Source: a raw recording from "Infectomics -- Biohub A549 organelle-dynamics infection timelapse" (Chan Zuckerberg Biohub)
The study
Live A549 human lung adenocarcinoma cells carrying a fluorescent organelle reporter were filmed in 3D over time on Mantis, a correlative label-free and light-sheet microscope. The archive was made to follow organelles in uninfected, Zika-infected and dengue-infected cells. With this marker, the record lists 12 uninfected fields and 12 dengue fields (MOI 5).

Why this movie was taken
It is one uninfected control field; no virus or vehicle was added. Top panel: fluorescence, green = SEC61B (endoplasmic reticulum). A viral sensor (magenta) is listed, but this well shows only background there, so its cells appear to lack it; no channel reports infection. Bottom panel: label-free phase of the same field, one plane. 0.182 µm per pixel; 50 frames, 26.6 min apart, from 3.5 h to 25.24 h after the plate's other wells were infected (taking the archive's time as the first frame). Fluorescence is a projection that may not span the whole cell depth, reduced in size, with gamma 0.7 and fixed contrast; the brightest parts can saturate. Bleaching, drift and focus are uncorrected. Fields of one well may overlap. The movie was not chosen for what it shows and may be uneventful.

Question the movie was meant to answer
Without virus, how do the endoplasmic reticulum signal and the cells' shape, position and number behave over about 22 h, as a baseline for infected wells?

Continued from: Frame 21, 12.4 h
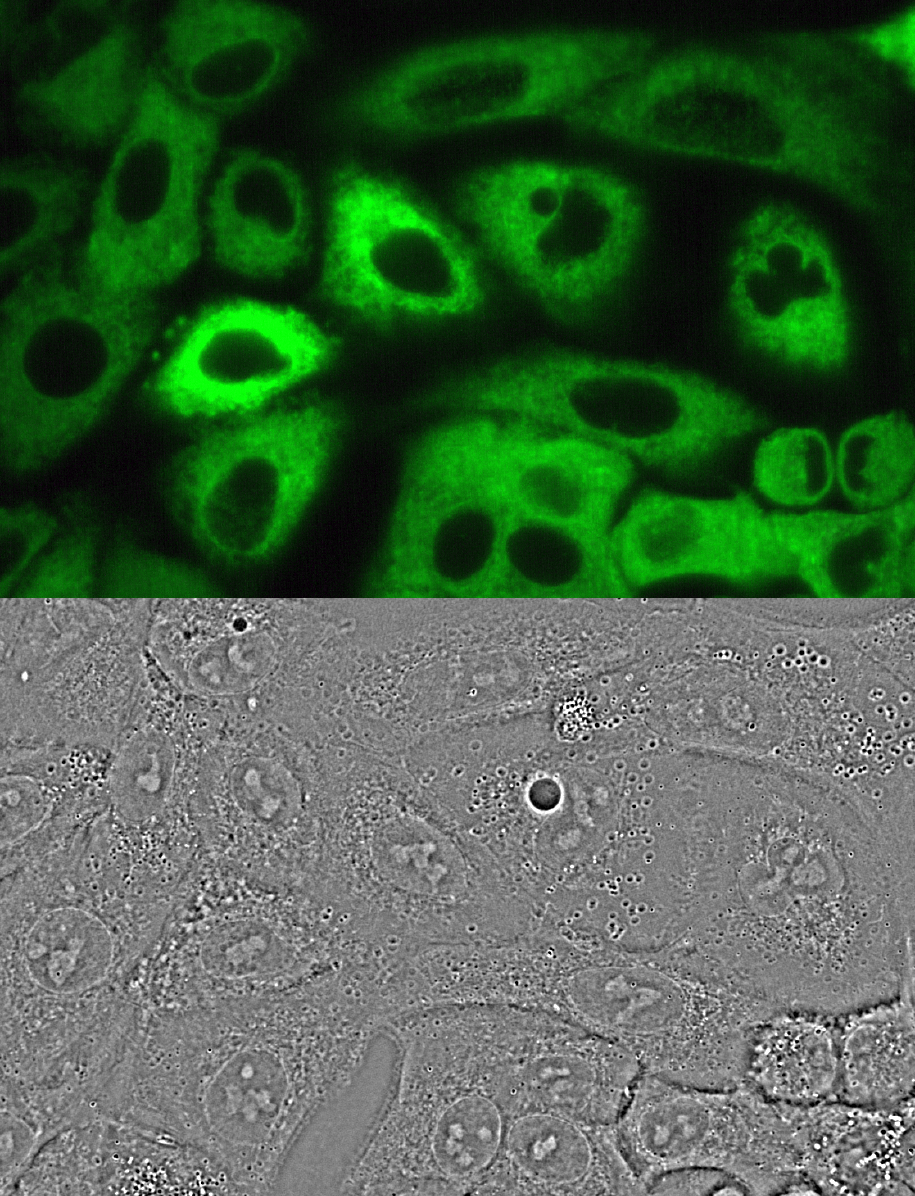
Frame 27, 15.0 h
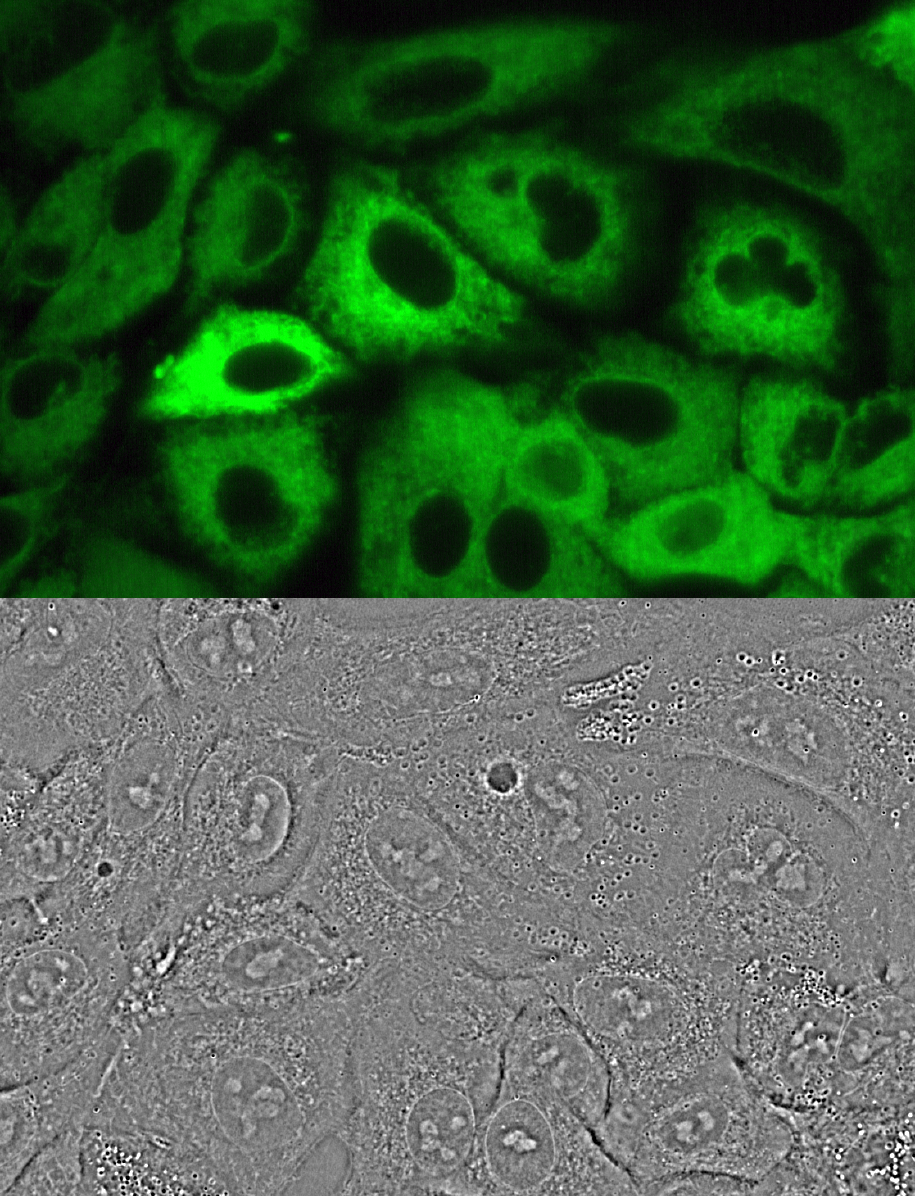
The flat cell at the left edge completes the fourth division seen here. It is still spread at 12.8 h, rounds up by 13.3 h, and by 13.7 h is two round daughters. Both are flattening by 14.1 h and by 15.0 h have ER-bounded nuclei with nucleoli, so rounding to respreading takes roughly two hours, much like the earlier divisions. The lower-right daughters respread too. Their SEC61B-poor zones have enlarged into irregular nuclei with nucleoli, showing ER excluded from re-formed nuclei, and a thin gap separates them.

As the sheet fills, its cells change shape. The elongated cell above the lower cluster draws in its long tail and becomes polygonal, while spreading neighbours reduce the central gap to a small remnant. A small cell in that cluster acquires refractile borders and distinct ER margins, probably thickening as neighbours crowd it. The brightest cell leaves small ER-containing fragments just outside its left border, probably torn retraction fibres.

The inclusion peaks at about 5.4 µm across near 13.5 h and is smaller by 15.0 h in both phase and ER hole, so it is probably shrinking rather than leaving focus. It also moves away from the nucleus, whose notch shallows but remains. The lobed nucleus persists.

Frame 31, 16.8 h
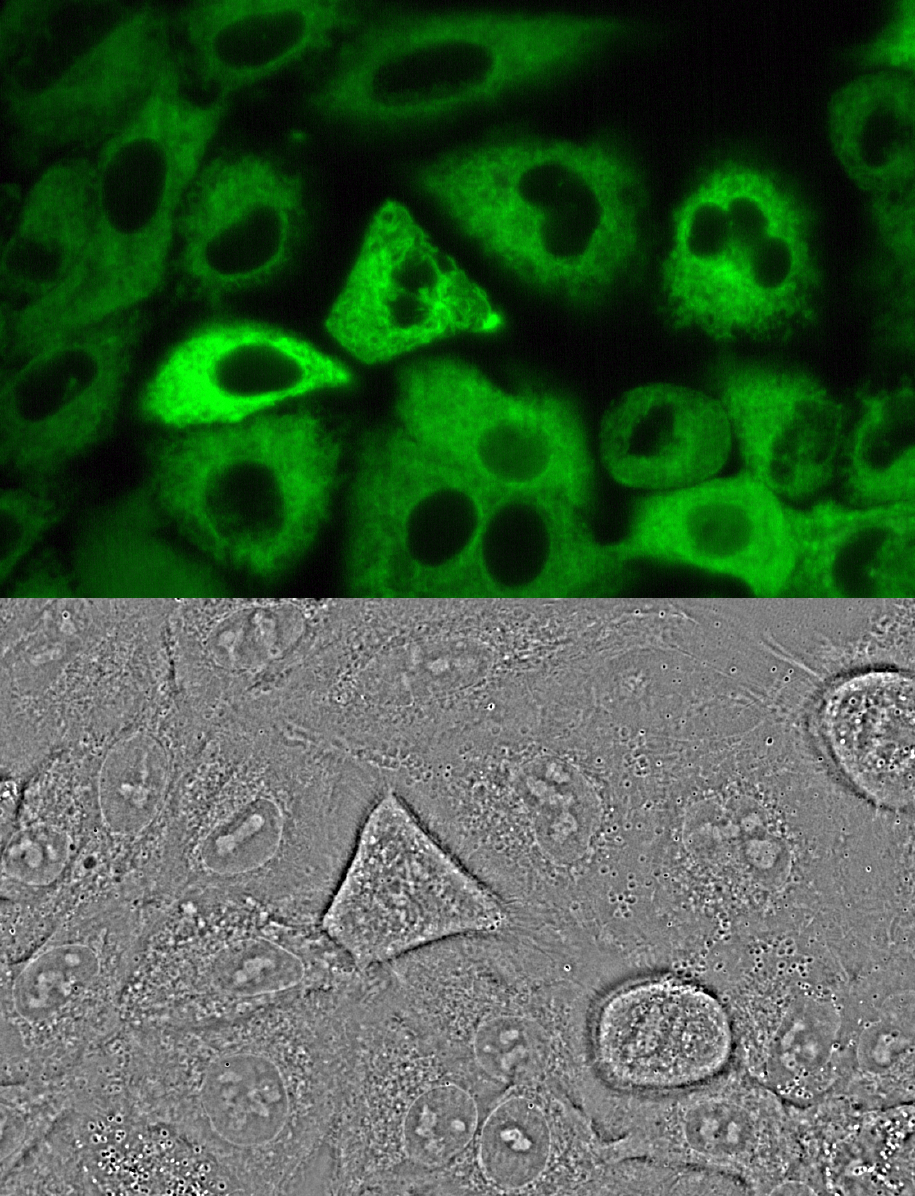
Three interphase cells round up at nearly the same time, probably entering mitosis, though none has divided yet. All are still flat with bounded nuclei at 16.4 h, although the large upper-right cell's nucleoli have already faded, as in prophase. By 16.8 h the central cell is a thick triangle still anchored at its corners, its ER gathered into coarse strands that cross a shrunken, ragged nuclear region, suggesting envelope breakdown. The former long-tailed cell is a refractile oval whose ER surrounds an irregular reporter-poor patch, probably condensed chromosomes. The upper-right cell has withdrawn to the edge as a refractile sphere with ER around a reporter-poor centre, leaving retraction fibres across its old territory. Rounding therefore takes under half an hour and transiently reopens space in the sheet; the near-synchrony may be chance.

The small crowded cell flattens again, so its thickening was reversible. The inclusion in the cell right of centre shrinks to about 3.2 µm by 16.4 h and vanishes by 16.8 h, while its ER hole closes, favouring real shrinkage over focus. That cell's nucleus stays notched, so the inclusion is not needed to hold the notch.

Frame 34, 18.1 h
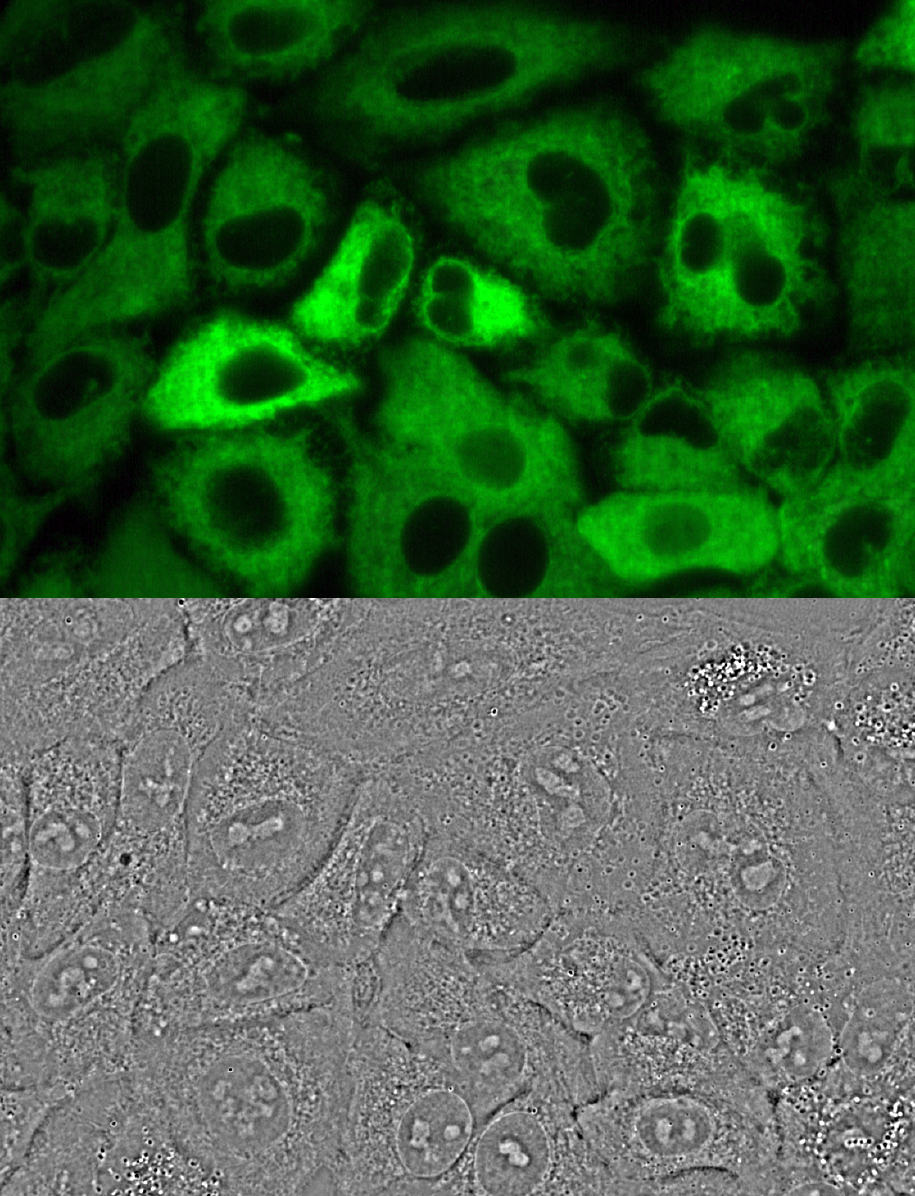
All three rounded cells complete mitosis, bringing the clearly seen divisions to seven. By 17.3 h the central and former long-tailed cells have each become two compact daughters with small SEC61B-poor zones. By 17.7 h they are flattening, and a refractile dot, probably a midbody, joins the central pair. By 18.1 h all four have larger ER-bounded nuclei with nucleoli, so round cell to re-formed nucleus takes about 80 min.

The upper-right rounded cell divided too, partly past the edge: by 17.3 h two granular cells with small ER-poor nuclear zones flank a bright bridge, probably a midbody, where it stood, and the bridge persists to 18.1 h. Its clustered refractile granules are shared between both daughters.

The new nuclei mostly sit toward the sister, with ER massed on the far side. Several are bent or lobed, including the upper-right daughter's, and one of the central daughters has an ER-lined cleft, suggesting uneven envelope reassembly around chromatin. Such reassembly might also explain the older cell's lobed nucleus, which now shows as two compartments. The daughters' spreading refills most of the space opened by rounding.

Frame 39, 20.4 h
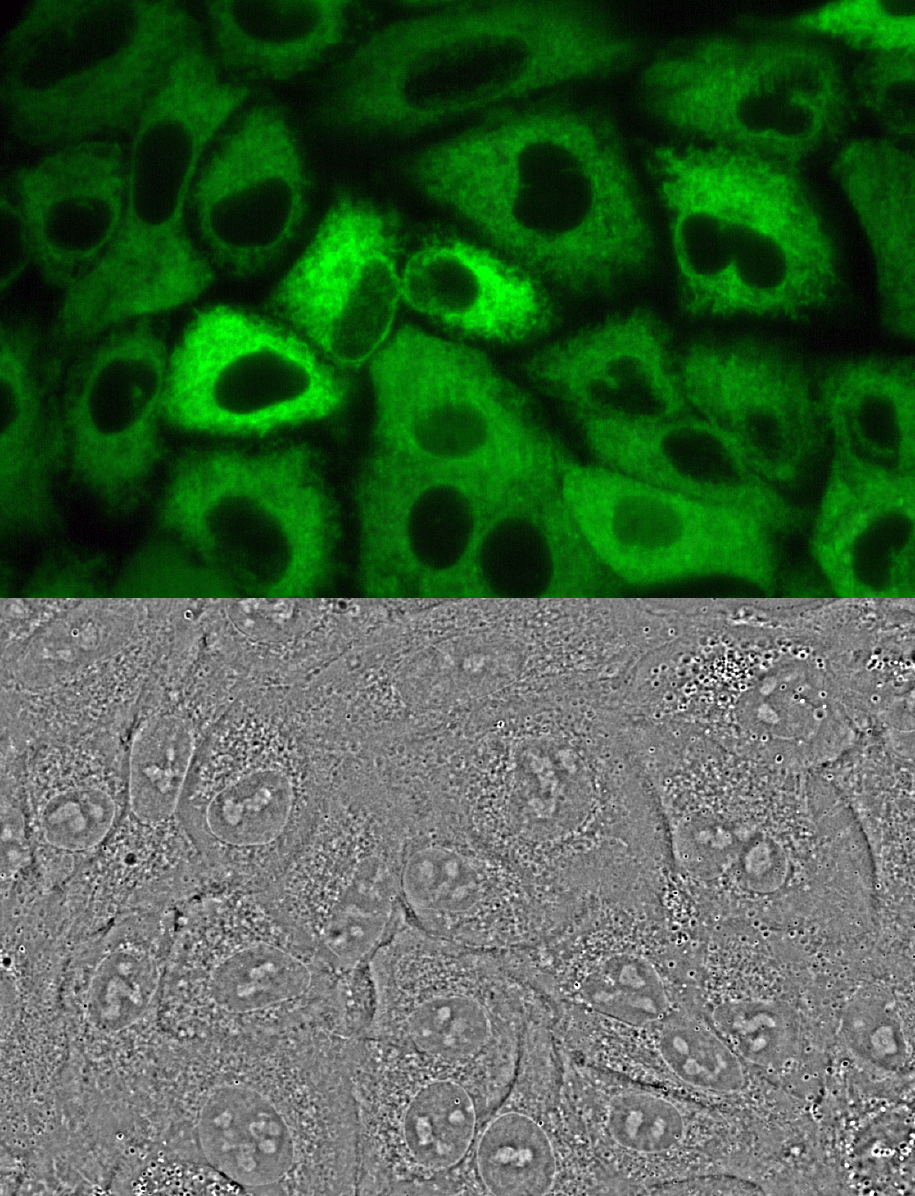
The daughters of the last divisions are finishing mitotic exit, and their nuclei are mostly smoothing out. In the right-hand central daughter, the ER-lined cleft that split the nucleus opens into a notch by 19.0-19.5 h, and the nucleus is a single oval by 20.4 h. Its curved sister nucleus and the crescent nucleus of the lower pair also become oval. Import-driven swelling and renewed cell spreading probably push out the infolded envelope. The other lower daughter still has ER signal intruding into its nucleus, so recovery is uneven. My suggestion that uneven reassembly explains long-lived lobing is therefore weaker, though not excluded.

The central sisters keep their mirror-image layout, with nuclei facing each other and ER on the far sides, while their margins come back into contact. In the older ER-rich cell to their right, whose lobed nucleus has persisted since 6.6 h, the two compartments that looked separate at 18.1 h draw together into a notched outline, fitting one lobed nucleus or two tightly apposed ones. I see no new division or death.

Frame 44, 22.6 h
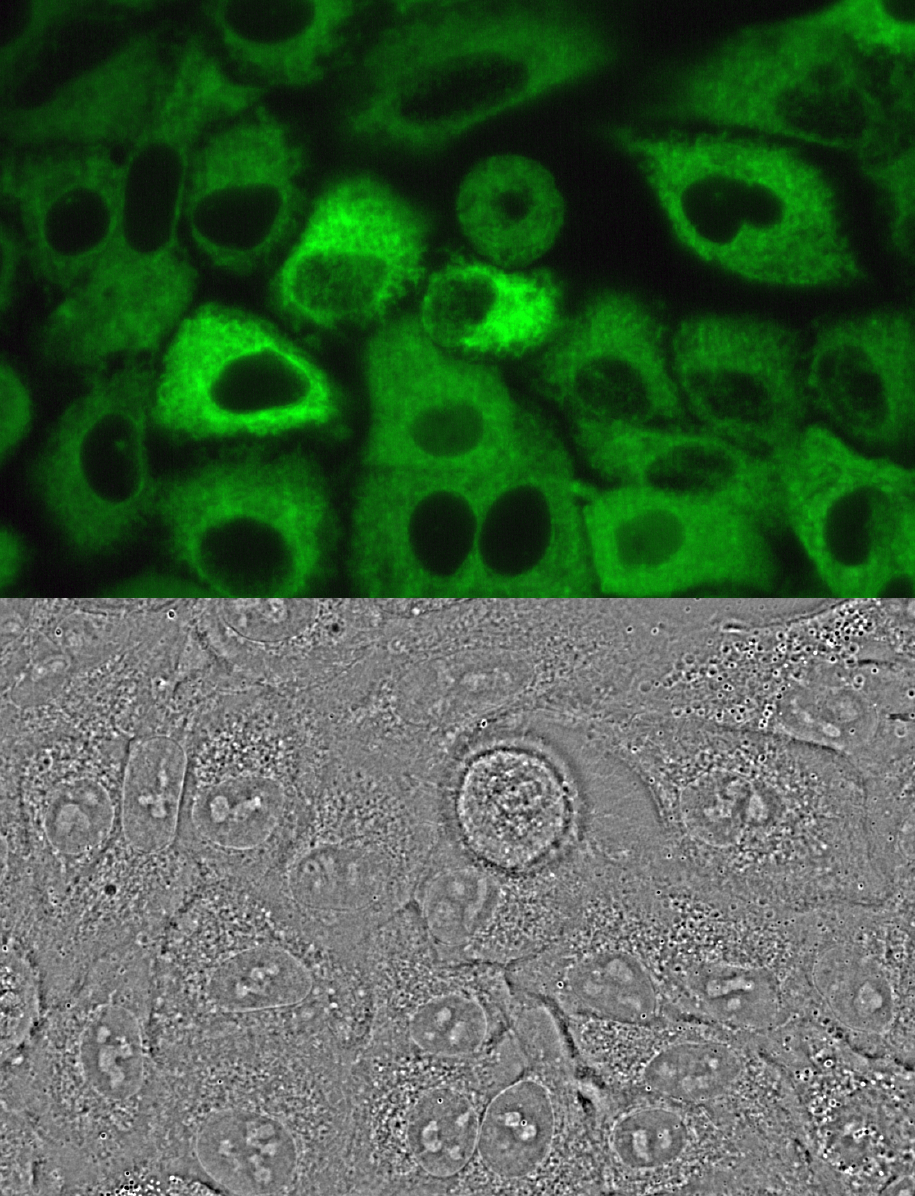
The large cell right of centre that earlier held the inclusion, beside the central sisters, is entering mitosis, so its notched interphase nucleus does not prevent this. At 21.7 h it is still flat, with an intact nucleus and nucleoli. By 22.1 h it remains spread, but ER signal breaks into the nuclear area and the nucleoli and nuclear boundary fade in phase, suggesting envelope breakdown is starting. By 22.6 h it is a sphere whose ER surrounds a small reporter-poor centre, probably chromosomes and spindle. Rounding again takes under half an hour and reopens the sheet, leaving faint radial traces that are probably retraction fibres. No daughters are visible yet.

The central sisters lose their mirror layout: the left one's nucleus swings beneath its ER, and a gap separates them, suggesting independent repolarisation. In the ER-rich cell to the right, the nuclear lobes separate and rejoin repeatedly, favouring one lobed nucleus, though focus may contribute. A rounded cell at the left edge may have divided, but it lies mostly out of view.

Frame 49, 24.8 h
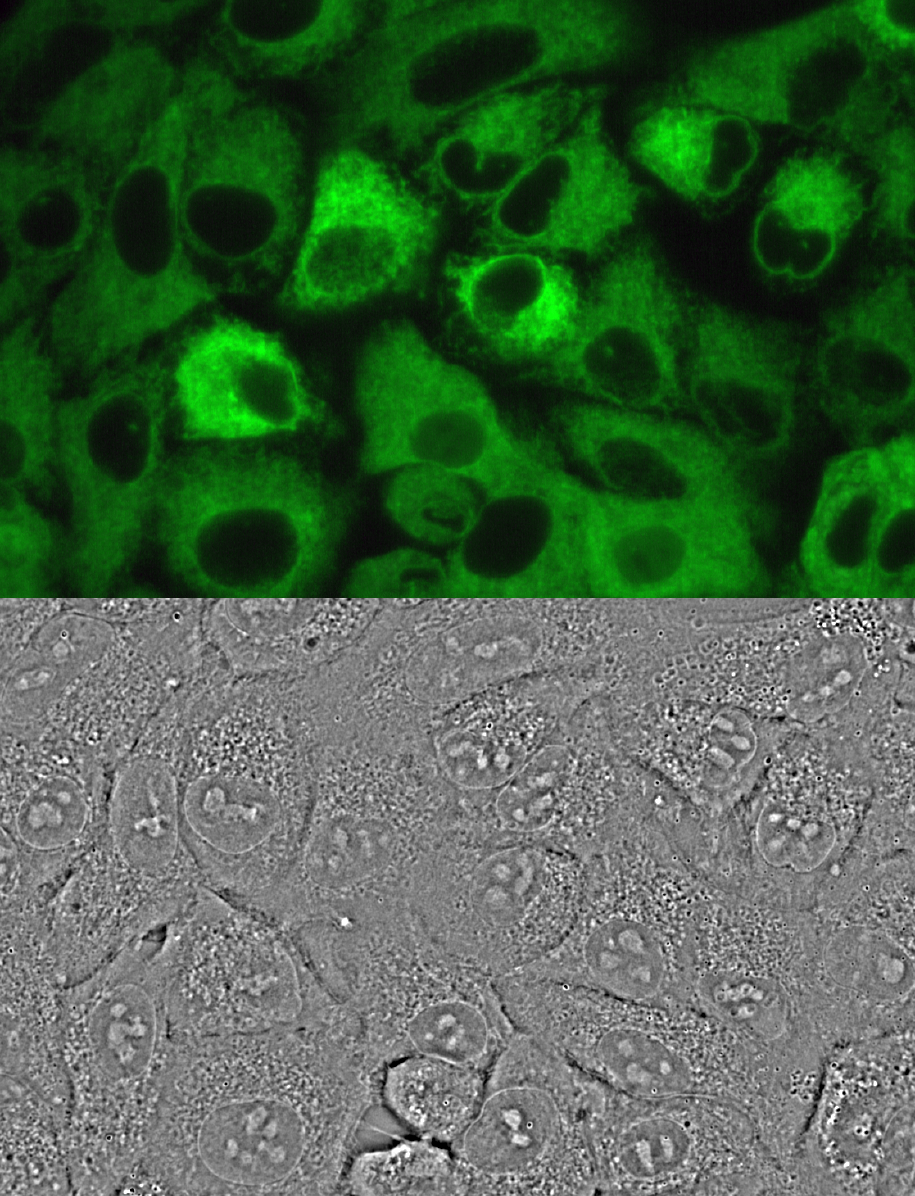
Three more cells divide, bringing the clearly seen divisions to ten without virus. The central mitotic cell is two daughters by 23.0 h. The neighbouring ER-rich cell, still flat with its lobed nucleus at 22.6 h, is round at 23.0 h, its ER enclosing one reporter-poor bar that is probably the metaphase plate and spindle. Its daughters appear by 23.5 h and have ER-rimmed nuclei by 23.9 h, so its lobed nucleus did not prevent two-way division. At the left edge, two cells with small ER-rimmed nuclei lie side by side by 23.9 h where a cell had rounded, so it probably divided as well.

By 24.8 h three of the four daughters in the two upper pairs have an ER-lined cleft or notch in the nucleus. Because the mothers' envelopes probably broke down, this supports notches arising during or after reassembly rather than being inherited intact.

One of the two tightly apposed lower cells rounds by 24.4 h and is two daughters by 24.8 h. Its neighbour's nucleus stays intact, which argues against a shared cytoplasm, since a binucleate cell would be expected to enter mitosis with both nuclei. Thin lamellae re-cover most of the substrate bared by the upper divisions, ahead of the ER.

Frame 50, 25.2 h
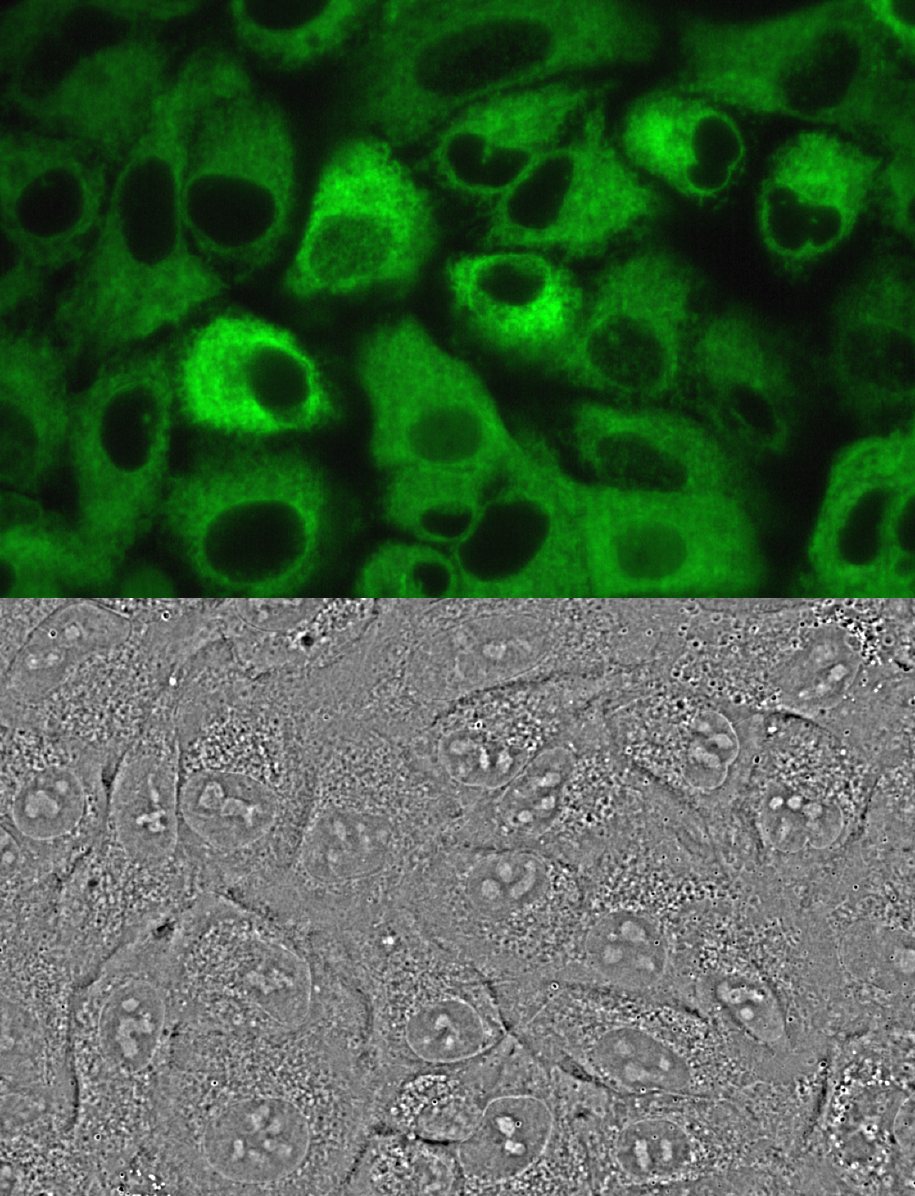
The two newest daughters, low in the central cluster, are leaving mitosis. At 24.8 h they were compact and refractile, with slit-like SEC61B-poor zones; by 25.2 h they have flattened, and those zones have widened into ER-bounded young nuclei. This fits envelope re-formation and import-driven swelling, although nucleoli are not yet clear in phase. The daughters also re-cover most of the bare substrate beside them, while the adjacent cell's nucleus remains intact.

The older daughters change less. Both nuclei of the upper-right pair remain notched about 2 h after their daughters appeared, so smoothing is variable and may outlast this recording. The faint cell below and to their left narrows around an elongated nucleus, perhaps under cytoskeletal tension or crowding.

The uninfected baseline therefore includes at least ten divisions, repeated rounding and respreading, reversible contraction, a vacuole-like inclusion that grew and vanished, migration, lobed nuclei and large shifts in ER distribution, with no clear death. Those features alone should not be read as dengue effects.

